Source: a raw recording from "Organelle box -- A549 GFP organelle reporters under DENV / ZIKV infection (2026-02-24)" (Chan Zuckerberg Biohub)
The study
Live A549 human lung adenocarcinoma cells, each well carrying one GFP-tagged organelle marker, are imaged in 3D every 6 h on a spinning-disk confocal: two uninfected wells, one Dengue-infected and one Zika-infected. For this marker there are 9 Zika fields (well D2), 9 Dengue fields (C2) and 17 uninfected fields (A2, B2).

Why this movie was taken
It is one field of this collection, made to follow organelles over time with and without infection; nobody chose it for what it shows. It is from the Zika well, D2. Left: GFP-tagged TOMM70, a mitochondrial outer membrane marker, as a maximum projection that may not span the whole cell depth (gamma 0.7, fixed contrast, brightest parts can saturate). Right: label-free phase, one plane. No channel reports which cells are infected. Four frames, at 0, 6, 12 and 18 h after the first; filming began a few hours after virus was added, dose not given. 0.352 µm per pixel. Cells can move, divide or detach unseen between frames. Bleaching, drift and focus are uncorrected; fields of one well may overlap and are not independent replicates.

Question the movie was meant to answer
In a Zika-exposed well, do the mitochondrial marker's distribution and brightness, and the cells' shape and number, change over 18 h, and does this differ from uninfected wells?

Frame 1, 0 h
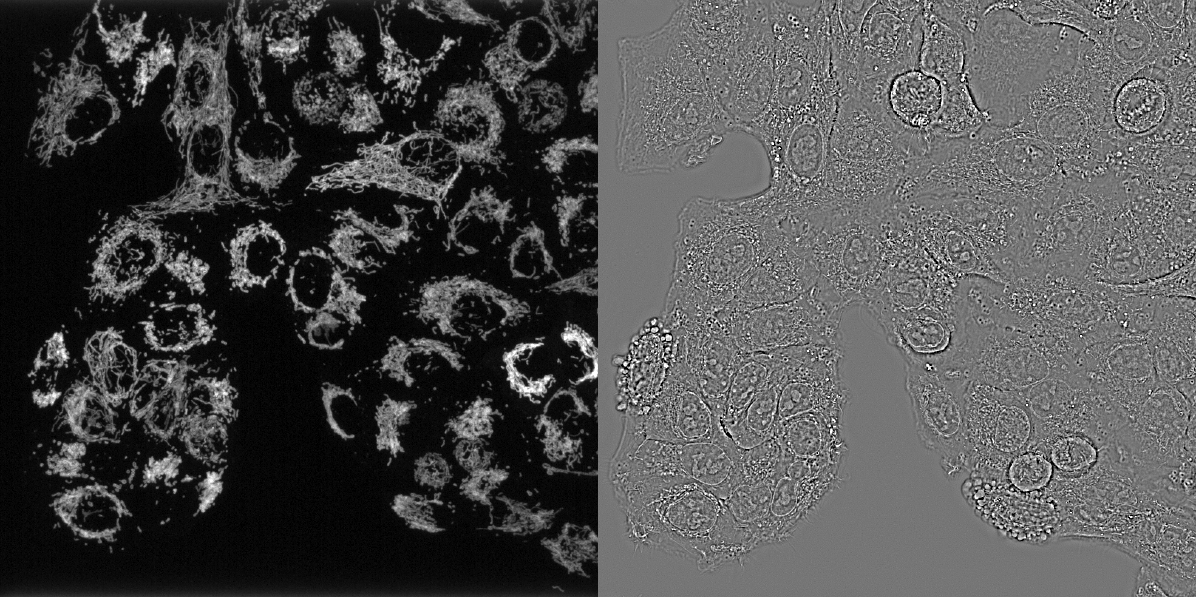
A549 cells, a lung adenocarcinoma line, grow here as a spreading epithelial sheet with cell-free gaps. TOMM70 sits in the mitochondrial outer membrane, where it receives precursor proteins, notably inner-membrane carriers, from cytosolic chaperones; in other work it also links to MAVS antiviral signalling (PMC7583919). Its GFP tag outlines mitochondria, whose shape reflects the balance of fusion, fission and transport along microtubules. Zika replicates on ER membranes, which contact mitochondria, and both elongation and fragmentation have been reported in infected cells (PMC7785723). The experiment asks whether this network and the cells themselves change over 18 h.

At this start, hours after virus addition, most cells look flat and attached, with mitochondria gathered around dark nuclei. Network shape already varies: stretched cells hold long, aligned filaments, while neighbours carry shorter pieces, and a few are much brighter, perhaps from differing tag expression or cell thickness. Rounded cells are probably dividing, so the population seems to be proliferating. One carries a chromosome-like band across its middle, as at metaphase, and two small touching cells are probably new daughters. Their mitochondria spread through the rounded body, as short pieces in one and as curled tubules in others, so division has not broken the network down equally. Two cells at the sheet margin are packed with vesicles or blebs, suggesting stress or death; uninfected wells hold similar cells at this time. Nothing identifies which cells are infected, so this variation cannot be attributed to Zika.

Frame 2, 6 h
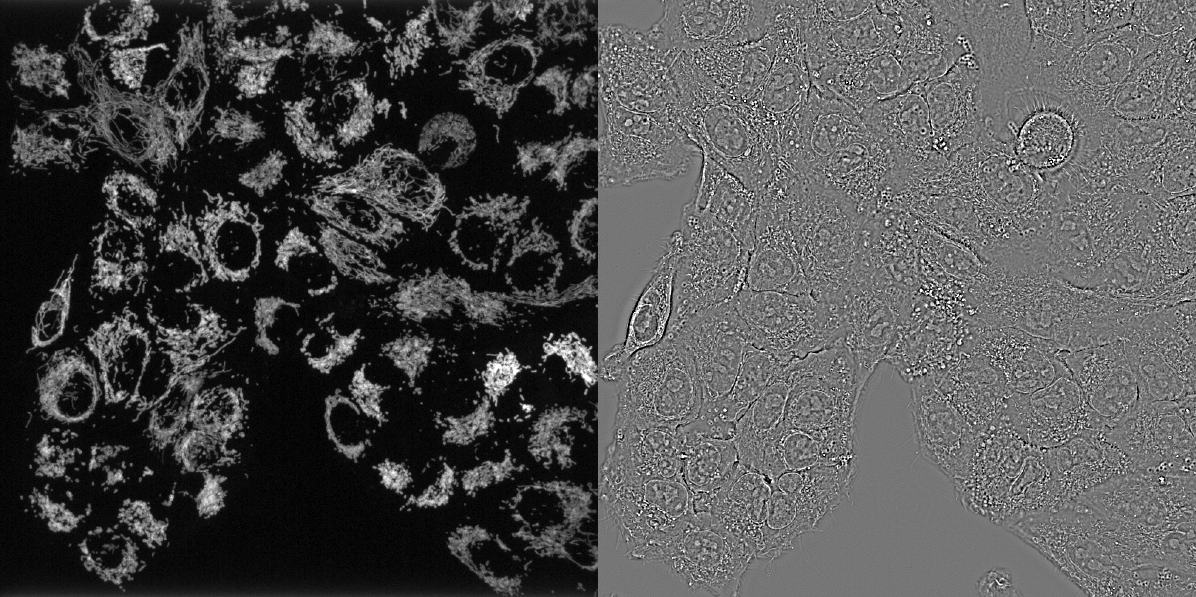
The sheet is still growing and spreading, with no collapse of the mitochondrial network. The rounded cells seen earlier are gone from their places, and flat neighbours with compact mitochondria now occupy those areas. They probably finished mitosis and respread, although division itself fell between frames. A newly rounded cell, held by fine retraction fibres, carries dim, finely divided mitochondria around a cleared zone, as expected if a spindle and chromosomes exclude them. Cells have also advanced into the gap between the two lobes, narrowing it.

Network shape remains cell-specific: stretched cells keep long filaments, while others hold short pieces or crescents beside the nucleus. Continuous stretches of network are on average about an eighth shorter than at 0 h, a small change that could reflect which cells are stretched. TOMM70 brightness shows no clear overall shift. Of the two vesicle-packed marginal cells, the lower one has probably flattened: a granule-rimmed group of cells now covers its place. Close to where the other sat lies a narrow, refractile cell with similarly bright mitochondria, which may be the same cell in another shape, though the gap between frames prevents proof. Another heavily vesiculated cell sits within the sheet, so stress seems limited to individual cells and may be reversible. None of this yet distinguishes Zika exposure from ordinary A549 growth.

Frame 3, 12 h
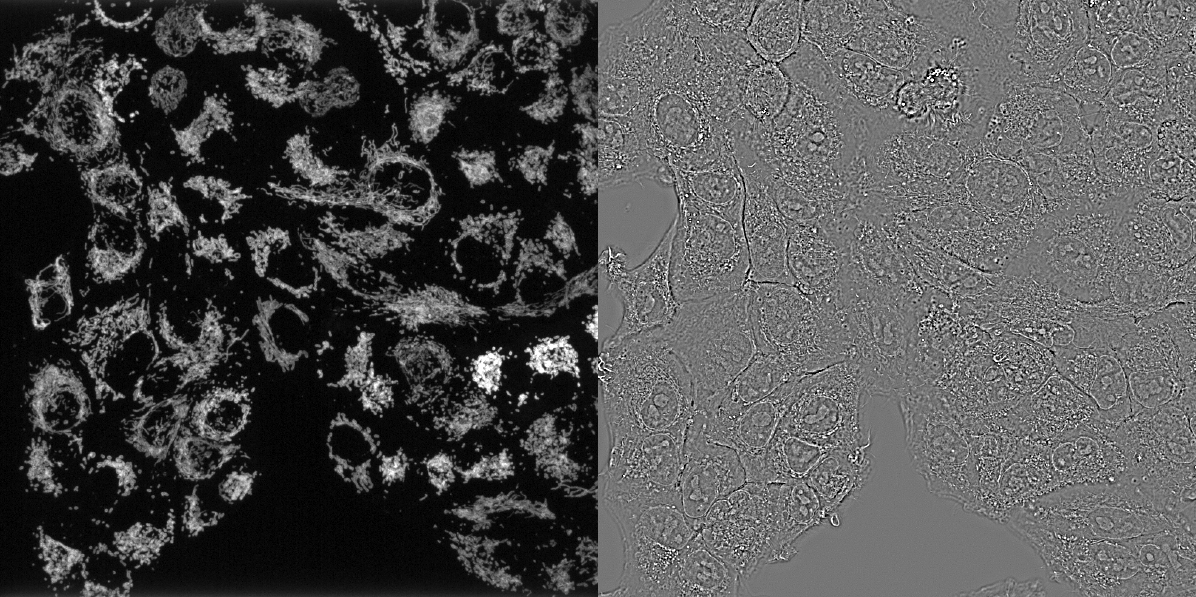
The sheet keeps growing and closing its gaps, and the TOMM70 network is being rearranged within cells and becoming more broken up, rather than lost. Across the field the average continuous stretch of network is now about a fifth shorter than at 0 h. Two other Zika fields fall by as much over the same time, while three uninfected fields fall by 0 to 7%. More fission, less fusion or fewer stretched cells could each contribute, and infection is a possible cause but not a demonstrated one.

The rounded cell seen at 6 h is gone; two compact, flat cells now lie near its place and are probably its daughters. Nearby, a rounded, two-lobed cell with dim mitochondria has a strongly blebbed surface. That fits late cytokinesis, when cortical contraction can cause blebbing, but a dying cell remains possible.

The narrow refractile cell at the margin has flattened, with mitochondria framing its nucleus, so it was probably poorly spread or migrating rather than dying.

A central cell has drawn its long filaments into a ring around the nucleus and a trailing bundle, while a neighbour now carries shorter pieces. Microtubule transport and local fission could explain this, as could a change in cell shape. Most cells keep their TOMM70 brightness, and a few remain much brighter.

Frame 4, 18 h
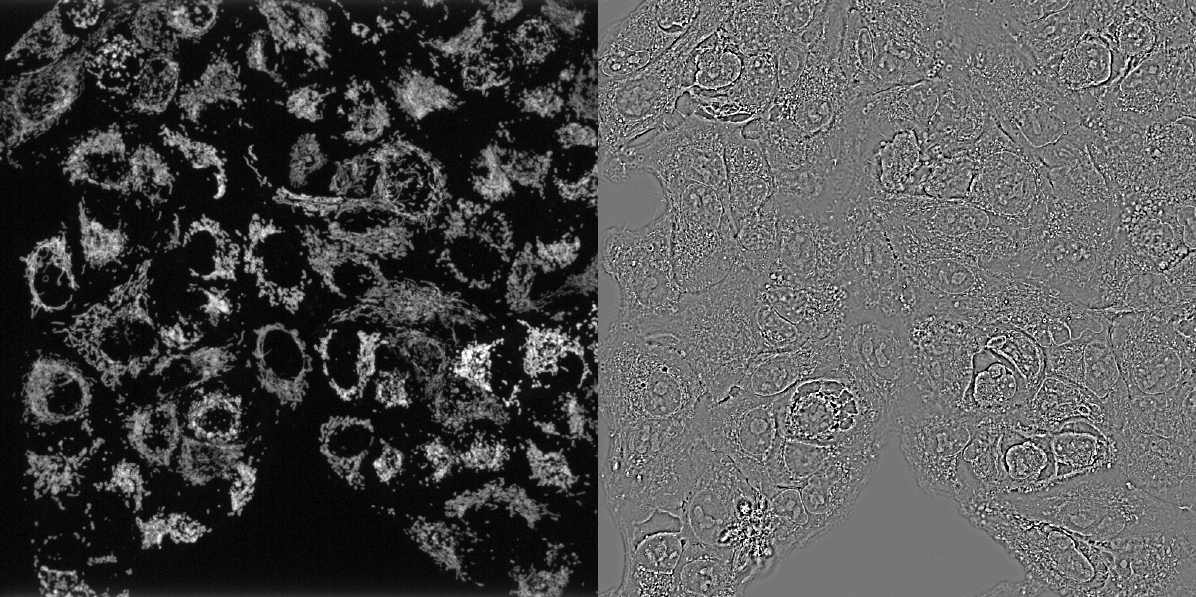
Mitochondria now look more broken up across much of the sheet, and some cells have contracted sharply, although the sheet as a whole still spreads. Continuous stretches of TOMM70-marked network average about a quarter shorter than at 0 h; two other Zika fields lose 26 and 31%, three uninfected fields 6 to 11%. Cells still differ: one crescent beside a nucleus has closed into a ring and another cell keeps an open, tubular network, but many neighbours carry stubby, beaded pieces. Zika fragments mitochondria in neural cells in other work (PMC7785723), so a viral effect is plausible. TOMM70 brightness shows no sheet-wide shift.

Several cells have compact, sharply refractile borders, some rounded up inside spaces they seem to have vacated, which suggests contraction. Such patches cover about 3% of the cell area, up from about 0.1% at 12 h; the other two Zika fields also reach about 3%, the uninfected ones at most about 1%. One cell has a collar of large vacuoles outside its intact mitochondrial ring. Near the margin, a heavily blebbed or vesiculated body lies over or within a cell whose mitochondria remain distinct. In other work, Zika causes ER-derived vacuolation (PMC6971992), so early cytopathic change is possible, though only infection labelling could tie it to virus in these cells.

The lateral and lower gaps have narrowed a little further. The blebbed two-lobed cell is gone. Two adjacent cells with similarly dim TOMM70, some 25 to 30 µm away, may be its daughters, but they too have sharp borders and the track is broken.

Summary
TOMM70 marks the outer membrane of mitochondria, whose shape reflects fusion, fission, transport and cell shape. In this Zika-exposed well, A549 cells remained a spreading, probably proliferating sheet for 18 h, while their mitochondrial network became progressively more broken up. At 0 h, flat cells held long filaments, short pieces or perinuclear crescents, while rounded, probably dividing cells had dim mitochondria in short pieces or curled tubules. By 6 h those cells were gone and flat neighbours occupied their places. One newly rounded cell appeared at 6 h, and a blebbed two-lobed cell at 12 h may have left two compact cells at 18 h. Divisions are therefore likely, though none was seen directly. The sheet progressively filled its gaps. Individual cells bundled or closed their mitochondria into rings, but across the field the average continuous stretch of network shortened by about a quarter, without collapse. At 18 h, several cells had contracted behind sharply refractile borders, one had large perinuclear vacuoles and a heavily blebbed body lay near the margin. Vesicle-packed cells were already present at 0 h, here and in uninfected wells.

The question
This movie, set beside five others, answers the question partly. TOMM70 distribution changes: the network shortens step by step at 6, 12 and 18 h, by 26% here and by 26 and 31% in two other Zika fields, against 6 to 11% in three fields from two uninfected wells. The difference holds across detection thresholds, though it is weaker when only isolated mitochondria are measured. TOMM70 brightness within mitochondria does not change. Cells cover more of the field, about 84% at 0 h and 95% at 18 h, and uninfected sheets spread too; cell number probably rises, but was not counted. Cell shape changes late: refractile, contracted patches reach about 3% of the cell area at 18 h in all three Zika fields and at most about 1% in the uninfected ones. These differences are consistent with infection, but all Zika fields come from one well, fields are not independent, and infected cells are unmarked, so a well effect cannot be excluded.

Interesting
1. Mitochondria broke up gradually while TOMM70 brightness held steady, more than in uninfected wells. Zika fragments mitochondria in neural cells (PMC7785723), but crowding or loss of stretched cells would also shorten the network. Confidence in the change is good, in its cause low. Infection staining of the same cells, and a fission inhibitor in control and Zika wells, would separate these.

2. Between 12 and 18 h one cell acquired a collar of large vacuoles while its TOMM70 ring persisted, and several others contracted, some seemingly tucked into neighbours. ER-derived vacuolation occurs in Zika infection (PMC6971992), but endosomal swelling, early death or cell-in-cell invasion would fit too. Staining for viral envelope, ER and endosomes, a membrane label in 3D and a death dye would test this.

3. Rounded cells had dim TOMM70, while neighbouring bright cells stayed bright in every frame. The dimness may reflect dispersed mitochondria or incomplete depth sampling; the bright neighbours may be a clone with high tag expression. Both patterns are visible, but their causes are guesses. Full-depth summed intensity, lineage tracking and a second mitochondrial marker would help.

